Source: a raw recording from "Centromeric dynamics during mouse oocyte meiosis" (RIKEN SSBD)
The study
Confocal time-lapses of mouse oocytes in meiosis, concerning SUMO, PIAS ligases, Sgo2 and PP2A at centromeres, and centromeric cohesion.

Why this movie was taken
It is one of several recordings of oocytes expressing dominant-negative PIAS tethered to kinetochores through a Rec8 fragment and CENP-C. Here the fragment is, by its name, the cleavable one (mNeonGreen-PIAS(dn)-Rec8f-CENP-C); companion movies use a non-cleavable fragment (nc). Left panel: fluorescence, a maximum projection of 10 planes 2.6 µm apart; green is mNeonGreen on the fusion, magenta is H2B-mCherry (chromosomes). Right panel: transmitted light, middle plane only. 147 frames, about 6.02 min apart, 0 to 879 min; 0.119 µm per pixel, field 30 µm. The stage at the first frame is not recorded, and no treatment time is given. Jumps of the whole field are probably the microscope re-centring. Images are smoothed, gamma 0.8, with fixed contrast per channel, so a weak channel can show mostly background; bleaching is uncorrected. The projection hides depth. The recording was not chosen for what it shows and may be uneventful.

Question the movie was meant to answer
In an oocyte expressing the cleavable tether, where is the green signal, if visible, and how do it and the chromosomes behave over time?

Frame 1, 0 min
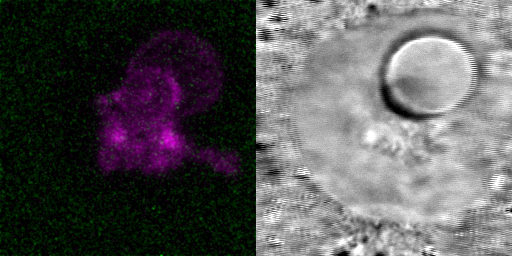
This is a mouse oocyte still in prophase I, with its nucleus, the germinal vesicle, intact. In transmitted light the smooth nucleoplasm, roughly 24 µm across, stands apart from granular cytoplasm. Inside it the large refractile sphere, about 10 µm wide, is the nucleolus. H2B-mCherry shows chromatin that is not yet individual bivalents: it forms a diffuse mass beside the nucleolus, with an extension, two denser patches that are probably clustered pericentromeric heterochromatin, and a faint rim around the nucleolus.

Normally the envelope breaks down when meiosis resumes, bivalents condense and a spindle aligns them. At anaphase I separase cleaves Rec8 cohesin on the arms, while Sgo2–PP2A protects centromeric Rec8 so sister chromatids stay paired until meiosis II. SUMO ligases of the PIAS family may help regulate these centromeric proteins. Here CENP-C should carry dominant-negative PIAS to kinetochores to oppose that activity. By its design, separase should cut the Rec8 linker, so mNeonGreen, presumably on the PIAS side, could leave kinetochores around anaphase I.

For now mNeonGreen forms no centromeric foci, and its weak, grainy signal is only about half as strong inside the nucleus as in the cytoplasm. The fusion is therefore probably kept out of the nucleus by the intact envelope, away from its targets, although cytoplasmic autofluorescence could give the same pattern at this level.

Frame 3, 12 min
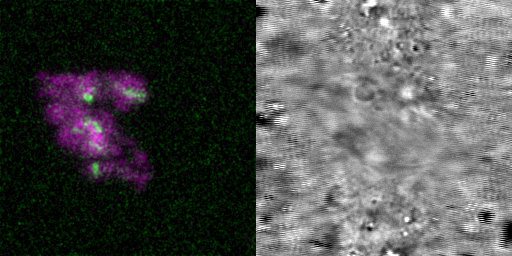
The oocyte is resuming meiosis: its germinal vesicle appears to have broken down by 6 min, as the smooth nuclear outline and refractile nucleolus are gone, leaving an ill-defined, granule-poor area. A focus shift could mimic this in a single plane, but the projected H2B rim around the nucleolus has vanished too, and the weak mNeonGreen background no longer dips over the nuclear area. Rising Cdk1 activity normally disassembles both structures. By 12 min the chromatin has gathered into lobed clumps, still without resolvable bivalents.

The mNeonGreen fusion, only just above background on the chromatin at 6 min, now marks compact spots, short arcs and a beaded row. These are probably clustered centromeres, as CENP-C targeting predicts, though no centromere marker confirms it. So the oocyte does express the fusion. The evening-out of the background followed within one frame by centromeric signal suggests that the fusion was held in the cytoplasm and reached kinetochores once the envelope opened. Cell-cycle-dependent CENP-C binding could also contribute.

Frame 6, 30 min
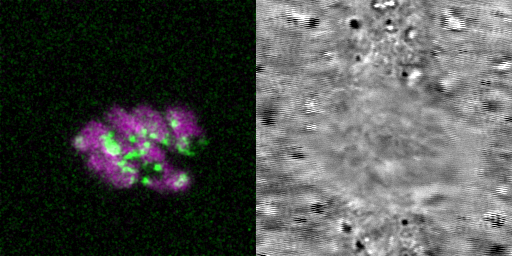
The condensing chromosomes are drawing together while their centromeres load more of the fusion and begin to come apart into separate foci. With fixed contrast, mNeonGreen clearly strengthens from 12 to 18 min, forming a beaded band along the inner face of the C-shaped chromatin. That hollow was probably left by the nucleolus, around which mouse centromeres usually cluster. By 24–30 min the band has broken up into many spots, although a large cluster and short bars remain. Continued binding from a cytoplasmic pool, or new synthesis, could explain the gain; changing depth may add to it.

H2B-mCherry goes from an open, roughly 14 µm-wide C to rounder lobes in a mass about 15 by 10 µm, with the hollow narrowing. Some foci sit at lobe edges or in the H2B-poor gap, as expected for telocentric chromosomes, supporting a centromeric identity. Early microtubules probably help gather the bivalents, but none are labelled, and there is no alignment yet.

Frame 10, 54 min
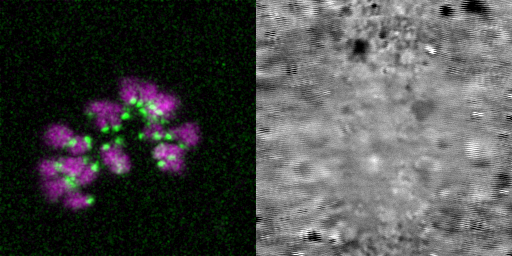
The bivalents are separating from one another as the oocyte enters early prometaphase. The H2B mass, compact until 36 min, opens fastest between 42 and 48 min and by 54 min forms a loose arc of distinct lobes, about 19 by 16 µm, so the earlier gathering was transient. Some lobes are probably single bivalents, but others still overlap in projection.

The centromere clusters come apart too. The large mNeonGreen patches stretch into bars by 42 min and are mostly discrete foci by 54 min. The fusion is probably redistributed rather than lost, because many bright foci remain. Many foci face the inside of the arc while H2B-rich arms point outward, strengthening the centromeric reading.

In other mouse oocyte studies, a growing microtubule ball pushes chromosomes outward onto its surface before they form a belt, with chromokinesins acting on the arms. That probably explains this layout, though leftover perinucleolar clustering could also set the inward orientation. No spindle is discernible in transmitted light, and the chromosomes are not aligned.

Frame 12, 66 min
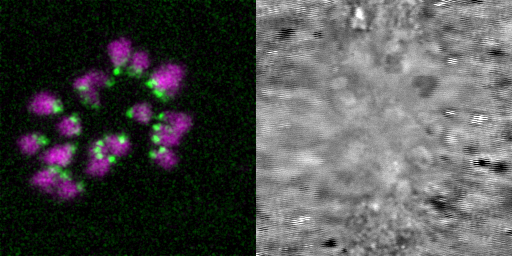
The bivalents continue to move apart and now sit around an open ring, their centromeres facing the chromosome-free interior. The H2B group grows from about 19 by 16 µm to 20 by 19 µm, with gaps already wider at 60 min and about fifteen lobes by 66 min. Mouse oocytes have 20 bivalents, so some must still overlap in projection.

Most mNeonGreen foci lie on the inner edge of a lobe, and the crowded foci between the upper lobes at 54 min have been drawn apart with their chromosomes. Arms-out, kinetochores-in is the arrangement of the prometaphase belt described in other mouse oocytes, where the growing microtubule mass pushes arms outward. This ring could be that belt seen end-on, or a shell flattened by projection. Few lobes have foci at opposite ends, so bi-orientation is not evident.

About forty foci can now be resolved, as expected if each of the 20 bivalents carries two homologous centromeres with fused sister kinetochores. Their summed signal has slipped to about 80% of its 36 min maximum. Bleaching or turnover on CENP-C is more likely than cleavage while separase should still be inhibited.

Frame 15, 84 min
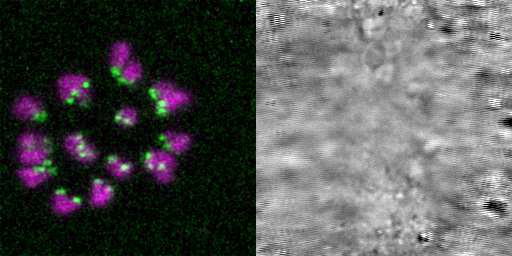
The bivalents keep spreading in prometaphase and are turning as they go, so more of them now show two centromere foci. The lower chromosome cluster comes apart from 72 to 78 min, and one of its bivalents moves outward by about 3 µm. The whole group widens only slightly, to about 21 by 21 µm, so the fast opening has slowed.

The newly isolated lower lobes carry paired mNeonGreen foci about 2 µm apart, probably the two homologous centromeres of one bivalent. Some pairs sit at both inner corners, with arms outward. The small central lobe shows foci at opposite ends at 72 min but not afterwards, which suggests rotation or unstable attachment rather than lasting bi-orientation.

Three or so interior lobes have foci over their H2B face rather than an edge. That favours a curved shell seen in projection over a simple end-on belt, though an oblique or incomplete belt remains possible.

The fusion remains on about forty centromere foci while its summed signal falls slowly, to about three quarters of its maximum, with no abrupt step that would suggest cleavage.

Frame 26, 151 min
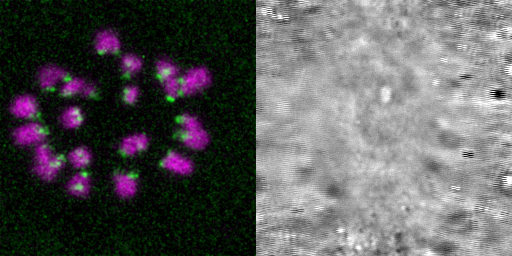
The oocyte remains in prometaphase: its bivalents keep individualising around a chromosome-poor centre without aligning. Spreading is slow, from about 21 to 23–24 µm across in one direction and little changed in the other. Separation is clearer: an elongated inner lobe resolves into two by 108–120 min, and a lower peripheral lobe also splits by 120 min, giving roughly seventeen lobes by 151 min.

Peripheral bivalents mostly keep their fusion-marked centromeres facing inward, consistent with arms being pushed outward by a microtubule mass, though microtubules are unlabelled. One inner bivalent turns and lengthens, with mNeonGreen near opposite ends from 120 to 138 min, but by 151 min it has turned again and the foci are less distinct. This may be brief tension from a tentative attachment, or just rotation in projection.

The centromeres keep their number of foci, about forty, but the fusion on them fades progressively: its summed signal is now about 55% of the 36 min maximum, while H2B-mCherry does not fall. With bivalents intact this is not evidence of separase cleavage, and oocytes carrying the non-cleavable tether fade in the same way. Bleaching, or turnover of the fusion on CENP-C, could explain it.

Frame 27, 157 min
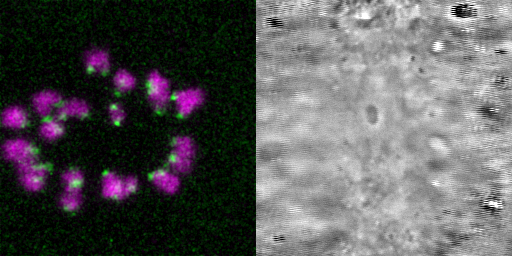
The chromosome-poor centre of the prometaphase group is emptying as interior bivalents join its periphery. After allowing for a shift of the whole field, the large inner bivalent moves outward by roughly 3 µm and now overlaps a lower peripheral one, which itself moves slightly inward. Another inner bivalent shifts about 1 µm toward its left-hand neighbours. The overall width barely changes, so this is rearrangement rather than expansion. It shifts the balance toward a prometaphase belt seen nearly end-on and away from the curved shell favoured earlier, although tilting of the group could produce some of these movements.

The small bivalent that stays inside now carries fusion foci at opposite ends, about 2 µm apart. This may reflect tension from opposing microtubules, but rotation is as likely after one frame.

A few mNeonGreen foci look more compact, but their summed signal is essentially unchanged from 151 min, so the slow decline of the fusion on centromeres has not reversed.

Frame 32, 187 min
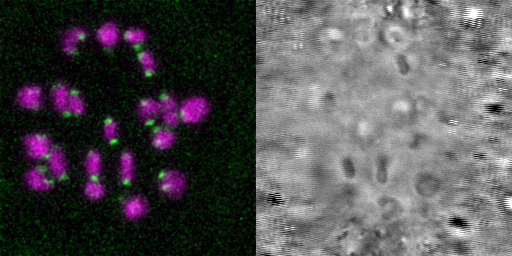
The oocyte is probably beginning to give its bivalents a common axis, as the prometaphase ring loosens and some chromosomes come under opposing pulls. The ring is evenly round at 163 min, then breaks open by 175 min, having stretched from about 19 µm at 157 min to 24–25 µm along one direction while barely changing across it. Nearly all 20 bivalents now look separable.

The small inner bivalent keeps its centromere foci at opposite ends throughout, reaching about 2.5 µm apart, which favours real tension over chance rotation. By 187 min two lower bivalents and one upper one have become slim rods, also seen in transmitted light, roughly parallel to it and with foci at or near their ends. Microtubules becoming bipolar would explain this: in other mouse oocytes the spherical spindle elongates at this stage and stretches the homologues (PMC12457643). Others remain round, unstretched and off any plate.

Stretching within the image plane argues against my earlier end-on belt reading, unless the group has tilted. The fusion still marks about forty centromere foci, though its summed signal is now a little over 40% of its maximum, continuing a gradual fade that precedes any separation of homologues.

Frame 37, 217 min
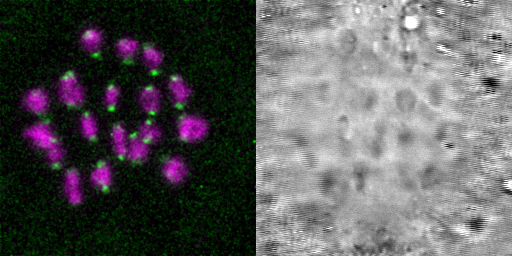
The oocyte is now bi-orienting its bivalents along a shared axis, an intermediate step toward alignment. About six or seven in the middle of the group carry fusion-marked centromeres at opposite ends, nearly all pointing the same way, whereas at 187 min only a few did. One slim rod keeps its foci about 4 µm apart from 199 to 217 min, which suggests sustained tension between homologous centromeres rather than chance rotation. Spindle microtubules pulling from two sides would explain this, though no poles can be identified.

Congression has probably begun. The lowest bivalent moves inward by roughly 3 µm, an upper-left one comes in by 205 min and then overlaps its neighbour, and the group shortens along the shared axis from about 23 to 21 µm. The earlier stretching was therefore transient. Several outer bivalents remain round or one-sided, and there is no plate.

The fusion stays on centromeres and the bivalents stay joined, so there is still no sign of separase activity.

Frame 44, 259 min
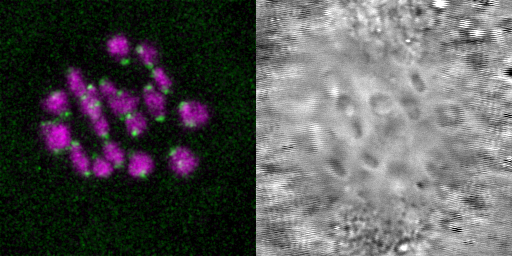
The oocyte is drawing its bivalents inward and giving more of them a common orientation, but it has not yet formed a metaphase plate. The group's length along the shared axis fluctuates until 241 min, so the shortening I called congression at 217 min was premature. It then falls steadily from about 21 to 17 µm by 259 min. Bivalents at both ends move inward, as expected of congression, although a tilting spindle could also shorten the projection.

By 259 min several slim rods lie nearly parallel, some overlapping end to end, with fusion foci at or near both ends where these can be resolved. Their common direction has turned by perhaps 15–20° since 217 min, probably because the spindle, itself unlabelled, is rotating as a unit. Several outer bivalents remain round, so they may be poorly stretched or viewed along their axis.

The fusion persists at centromeres and no homologues have separated, so separase activation is still not evident.

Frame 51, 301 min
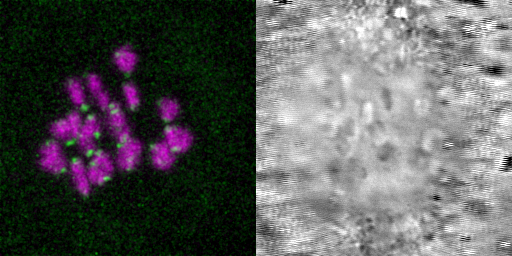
The oocyte continues to reorganise its bivalents in prometaphase without gathering them into a plate. Several stay as slim, roughly parallel rods with fusion foci at or near their ends. From 289 min a line of two or three lies nearly end to end in the middle of the group, so some bivalents probably share an orientation without sharing an equator, unless they sit at different depths. The shortening that I read as congression at 259 min has not clearly continued.

The outer bivalents remain mobile. At the upper right, an overlapping pair resolves into a rod and a rounder bivalent by 289 min. The round one then moves about 2–3 µm toward two neighbours that have come together, and a gap now separates this trio from the main group. The uppermost bivalent stays apart, with its clearest focus facing inward. Continuing attachment and error correction could explain these movements.

The fusion persists and no homologues separate, so there is still no sign of separase activity. Without a control, slow alignment cannot be attributed to PIAS(dn).

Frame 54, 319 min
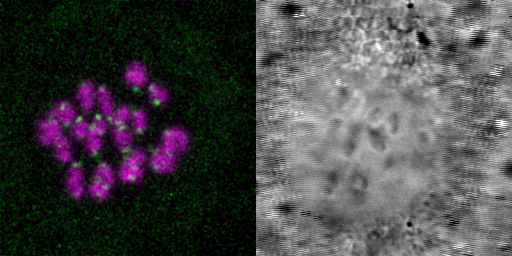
The oocyte is still trying and revising bivalent positions in prometaphase, with individual chromosomes moving several micrometres but no plate forming. The rounder bivalent at the upper right reverses its earlier approach: its separation from the uppermost bivalent falls steadily from about 7.5 to 3.5 µm as it leaves the two neighbours below. It shows centromere foci at opposite ends at 307 and 319 min, consistent with attachment to both sides, though the foci lie only about 2 µm apart, so strong stretch is not evident.

The middle line of nearly end-to-end rods breaks into shorter, offset bivalents by 313 min, and nearly all 20 can be separated by 319 min. Error correction that releases and remakes attachments could explain this, as could tilting of the spindle. Several peripheral rods remain roughly parallel, so some common axis survives.

The fusion dims between 307 and 313 min and does not recover by 319 min, when its summed signal is about a quarter of its maximum, though more than thirty centromere foci can still be found. The bivalents remain joined, so this is gradual loss of signal, by bleaching, turnover or changing depth, rather than separase activity.

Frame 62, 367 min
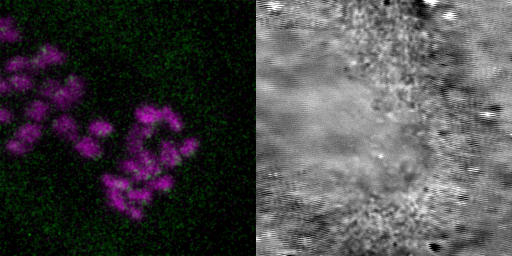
The oocyte has entered anaphase I: its homologues are pulled apart into two groups, implying that separase has cut arm cohesin. From 325 to 349 min the outer bivalents are drawn in, until about 20 compact, still joined bivalents are evenly spaced across a rounded group about 17 by 15 µm, many of them in focus together in the single transmitted-light plane. That is probably a metaphase I plate seen nearly face-on, which would look like no plate at all. By 361 min the bivalents are drawn into parallel streaks, their centromeres still carrying the fusion, while the group's outline barely changes, so the spindle axis must now lie partly in the image plane. By 367 min two groups lie roughly 15 µm apart, one partly outside the field, with more than 20 lobes in total. This supports homologue separation rather than bivalent scattering. Two lobes trail on the inner side of the cut-off group, possibly lagging or merely displaced by projection.

About forty fusion foci are still present at 361 min, but their summed signal had already fallen to about 15% of its maximum before homologues moved apart. At 367 min the foci are paler and fewer, but H2B-mCherry dims too and part of one group is out of view. Release by separase cannot be separated from this earlier fading.

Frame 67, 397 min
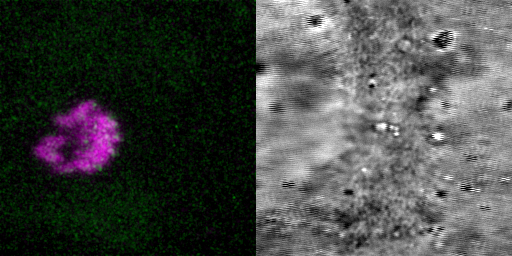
The oocyte is completing anaphase I and entering a telophase-like state, packing a segregated set of chromosomes into one compact mass. At 373 min one group is cut off by the field edge and only dim lobes lie elsewhere. From 379 min a single group remains in view. It shrinks from about 11.5 by 10 µm, with distinct lobes, to a ring by 385–391 min and a thicker C about 10 by 9 µm by 397 min. The ring suggests dyads arranged around a spindle seen nearly end-on. Its sister group lies outside the field or imaged depth, so whether this set belongs to the oocyte or the polar body is unresolved. Smooth rounded contours meeting at a notch at 379 min may reflect polar body extrusion, but cytokinesis is not proven.

Fusion foci stay on the set throughout, about twelve to eighteen in each frame from 379 min, without weakening overall by 397 min. By 391 min they gather along one side of the rim, as would be expected if centromeres lead toward a pole. The faintness at 367 min was therefore not complete release. Partial cleavage, protection of the linker by Sgo2–PP2A or rebinding could explain the remainder.

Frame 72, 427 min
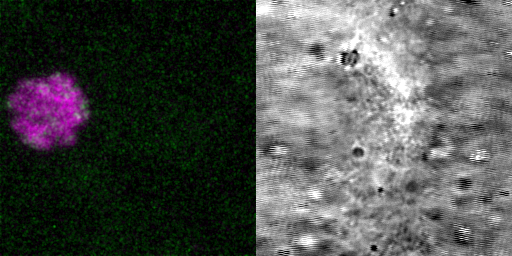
The segregated chromosome set finishes packing together after anaphase I and then begins to loosen slightly. The open C closes fast: its notch is shallow by 403 min, and by 409 min the dyads form a filled, rounded mass about 8.5 µm across. It then widens slowly to roughly 9.5 by 9 µm by 427 min, with a more lobed edge. Mouse oocytes normally go from meiosis I to II without rebuilding a nucleus, so this may be early reorganisation around a new spindle, although tilting could also change the outline. No nuclear envelope is evident, no spindle is labelled, and the set could still belong to the polar body.

Fusion foci are distinct at the rim from 403 min and both at the rim and over the mass at 409–421 min, when 20–26 can be found, close to the 20 centromere pairs expected in one set of dyads. Their summed signal rises by about half from 397 to 421 min, then slips back at 427 min. Some fusion therefore remains on, or has returned to, centromeres after anaphase I: incomplete cleavage, or rebinding of intact fusion once separase is inhibited again, could explain this, as could crowding or depth in the compact set.

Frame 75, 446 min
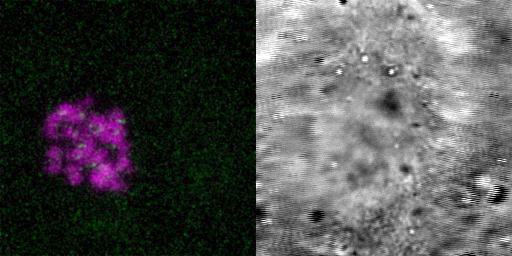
The segregated chromosomes are coming apart from their post-anaphase mass, probably as the oocyte enters prometaphase II and a new spindle begins to move its dyads. The H2B mass lengthens slowly, from about 9 to 11 µm by 440 min, while gaps start to appear inside it. By 446 min it has opened abruptly into roughly ten to twelve lobes over about 10.5 by 11.5 µm. This supports the reorganisation I suggested at 427 min and makes tilting alone unlikely. The smooth, granule-poor cytoplasm around the lobes could be the spindle region, but no microtubules are labelled. Renewed individualisation favours the oocyte's own set over the polar body's, without proving it.

The fusion forms brighter patches over the mass at 440 min, then about fifteen small foci on or beside lobes at 446 min, with about a third less summed signal, partly because crowded centromeres are coming apart. Some therefore remains at probable centromeres well after anaphase I. The lobes overlap too much to show whether sister chromatids are still paired, so centromeric cohesion cannot yet be judged.

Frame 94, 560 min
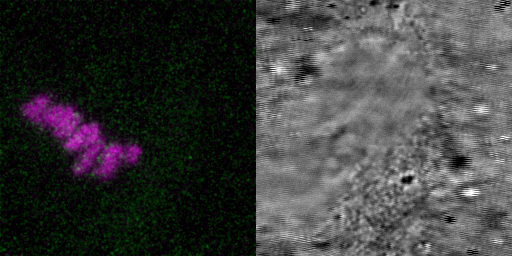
The oocyte has passed through prometaphase II and gathered its chromosomes into a metaphase II-like plate. Scattering comes first: from 464 to 506 min the dyads spread apart, with outliers on opposite sides up to about 23 µm from each other at 482 min. They may have been near opposite spindle poles. The outlying chromosomes then congress: the most distant one closes in from 500 to 512 min, and by 518 min all those in view have joined the group. The group then narrows from a 6 µm-wide band at 542 min to a plate about 15 by 4 µm at 560 min, flanked by smooth, granule-poor cytoplasm that is probably the spindle.

This strengthens the case that the set is the oocyte's own. Stable alignment normally needs paired sisters pulled from both sides, and several rods lie across the plate, so most sister centromeres probably remain cohesive; overlap prevents counting single chromatids.

Only about ten to fifteen faint fusion foci can be found in most frames, mostly among the central chromosomes, and they are no fainter at 560 min than at 482 min. The signal has thus levelled off near noise; bleaching, turnover or crowding could explain its low level, so new separase cleavage is not implied.

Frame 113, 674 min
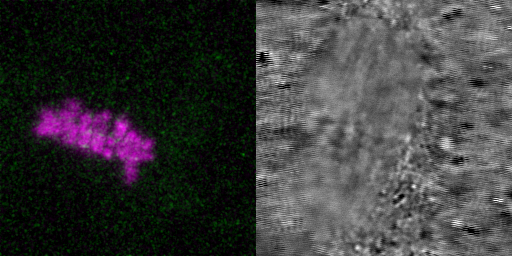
The oocyte is holding its chromosomes in a metaphase II-like plate, with no anaphase. In mouse eggs this arrest normally lasts until fertilisation, because Emi2 restrains APC/C and so keeps separase inhibited; that probably applies here. The plate turns by about 15–20° by 578 min and then rocks back and forth over roughly 20°, rather than holding one direction. The granule-poor cytoplasm on both sides, faintly streaked across the plate, is probably the spindle, moving with it.

Individual chromosomes remain mobile. At 596 min one lobe projects on each side of the plate, but both are back among the others by 614 min, when new lobes project. The plate stays about 14–15 by 4–5 µm, apart from short broadenings near 632 and 650 min, and one lobe still protrudes at 674 min. Attachment adjustment, or arms swinging out from aligned centromeres, could explain this. Lasting scatter, expected if many sisters had separated, is absent, although a few single chromatids could be hidden.

Faint fusion foci, usually around ten, lie over the plate throughout without a clear trend, so a little fusion probably persists at centromeres, close to the limit of detection.

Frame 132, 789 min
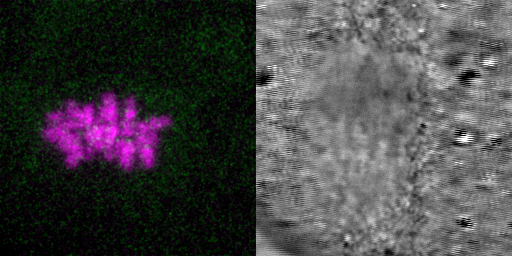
The oocyte still holds its chromosomes around a metaphase II-like equator, but they form a broader, looser band than the plate at 674 min. The band widens from about 5 µm to roughly 7 µm by 710–716 min, tightens to about 6 µm around 734–752 min and is again about 7 µm wide at 789 min, so it fluctuates, with no progressive split into two groups. One chromosome stands clear of the band at 692–698 min, but no isolated one remains by 710 min.

At 753 min several rods lie parallel across the band, with lobes on both sides. These are probably dyads whose chromatid arms, free of arm cohesion since anaphase I, extend toward opposite poles while centromeres stay joined. Tilting could also broaden the band, and paired lobes could hide some separated sisters, so weakened centromeric cohesion is not excluded. The band loses most of its slant by 692 min, with the granule-poor region, probably the spindle, now lying roughly perpendicular to it.

Pale fusion specks over the band barely exceed noise, so they cannot show where centromeres lie or whether sisters are paired.

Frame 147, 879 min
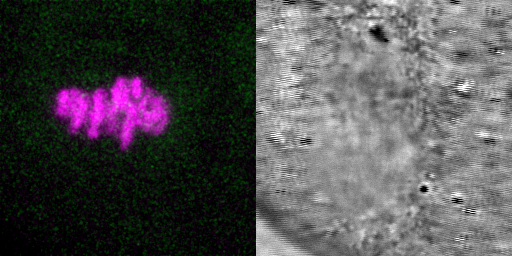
The oocyte remains in what is probably metaphase II arrest to the end of the recording, with chromosomes moving about the equator but no anaphase. The broad band I described at 789 min was not lasting loosening. Its core is already narrower by 807 min, row-like lobes project from one side at 831 min, and by 879 min the core is about 5–6 µm wide with one rod still protruding. These lobes come and go without forming two groups, which suggests chromatid arms swinging or attachments adjusting, although spindle rotation could contribute.

No chromosome stays isolated from the band, and at 879 min several rods lie across it. After more than five hours near the equator, most dyads have probably kept enough centromeric cohesion to balance opposing pulls. Overlap may still hide single chromatids.

A few pale fusion specks lie near the bases of projecting lobes at 831 min, where centromeres would be expected, but they barely exceed noise. Most of the fusion signal was lost gradually during meiosis I, before homologues separated, so separase cleavage cannot be its main cause; bleaching or turnover on CENP-C fits better, and any extra release at anaphase I is too small to measure here.

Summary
This mouse oocyte matured from prophase I to a metaphase II-like state. Its germinal vesicle broke down by about 6 min, and by 12 min the fusion marked probable centromeres on condensing chromatin. Bivalents separated from 42 min into a ring or shell, mostly with centromeres inward and arms outward (54–84 min), probably pushed by an unlabelled microtubule mass. From about 187 min, some became slim rods with foci at opposite ends, consistent with bi-orientation. By 349 min about 20 bivalents were evenly spaced in a rounded group, probably a plate seen nearly face-on.

Homologues separated at 361–367 min, implying that separase had cut arm cohesin. The set that stayed in view, probably the oocyte's, compacted by 409 min and reopened at 446 min without an evident nucleus. Its chromosomes scattered until about 506 min, gathered by 518 min and aligned by 560 min. The plate fluctuated in width and orientation until 879 min without anaphase, as expected if Emi2 restrains APC/C and centromeric cohesion holds most sisters together.

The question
The movie answers partly. It clearly shows mNeonGreen as centromere-like foci throughout meiosis I (12–361 min; see 84 and 259 min). About forty are resolved for hours, the number expected for 20 bivalents, although no independent centromere marker confirms their identity. It also clearly shows bivalents individualising, homologues separating (361–367 min) and a metaphase II-like plate forming (560 min) and persisting.

It does not show the tether being cut. The summed fusion signal peaks at 36 min and falls smoothly to about half by 151 min and 15% by 355 min, before homologues part. Three companion oocytes with the non-cleavable tether fade similarly, so bleaching or turnover, not separase, probably causes most of the loss. About 20 foci were still found on the compact set (409–421 min), so release at anaphase I was not complete. By 560–879 min they were near noise, and paired sisters cannot be counted in projection.

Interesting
1. The fusion appears on chromatin only around envelope breakdown. Before it, weak mNeonGreen signal is about half as strong in the nucleus as in the cytoplasm; a companion oocyte that broke down about an hour into its recording showed the same dip, and foci one frame later. Nuclear exclusion is therefore likely, though autofluorescence and cell-cycle-dependent CENP-C binding may contribute. A nuclear-targeted fusion and photobleaching recovery would test it.

2. The fusion fades several-fold on centromeres during prometaphase I while H2B-mCherry does not fall. The decline is certain, its cause is not. If it is turnover rather than bleaching, the dominant-negative PIAS would be scarce at kinetochores when separase acts. Imaging at longer intervals, or photobleaching recovery, would separate the two.

3. Meiosis II chromosomes scatter up to 23 µm apart at 482 min, then return. The scatter is clear, but its cause is not: dyads may visit spindle poles before congressing, or some outliers may be single chromatids with weakened cohesion. Here no stray chromosome persists at the end, whereas the three non-cleavable companions had either widely scattered chromosomes or a band with strays; one cleavable companion also ended with a stray. These few oocytes only hint at a difference. Tracking with a separate centromere marker and chromosome spreads would test it.

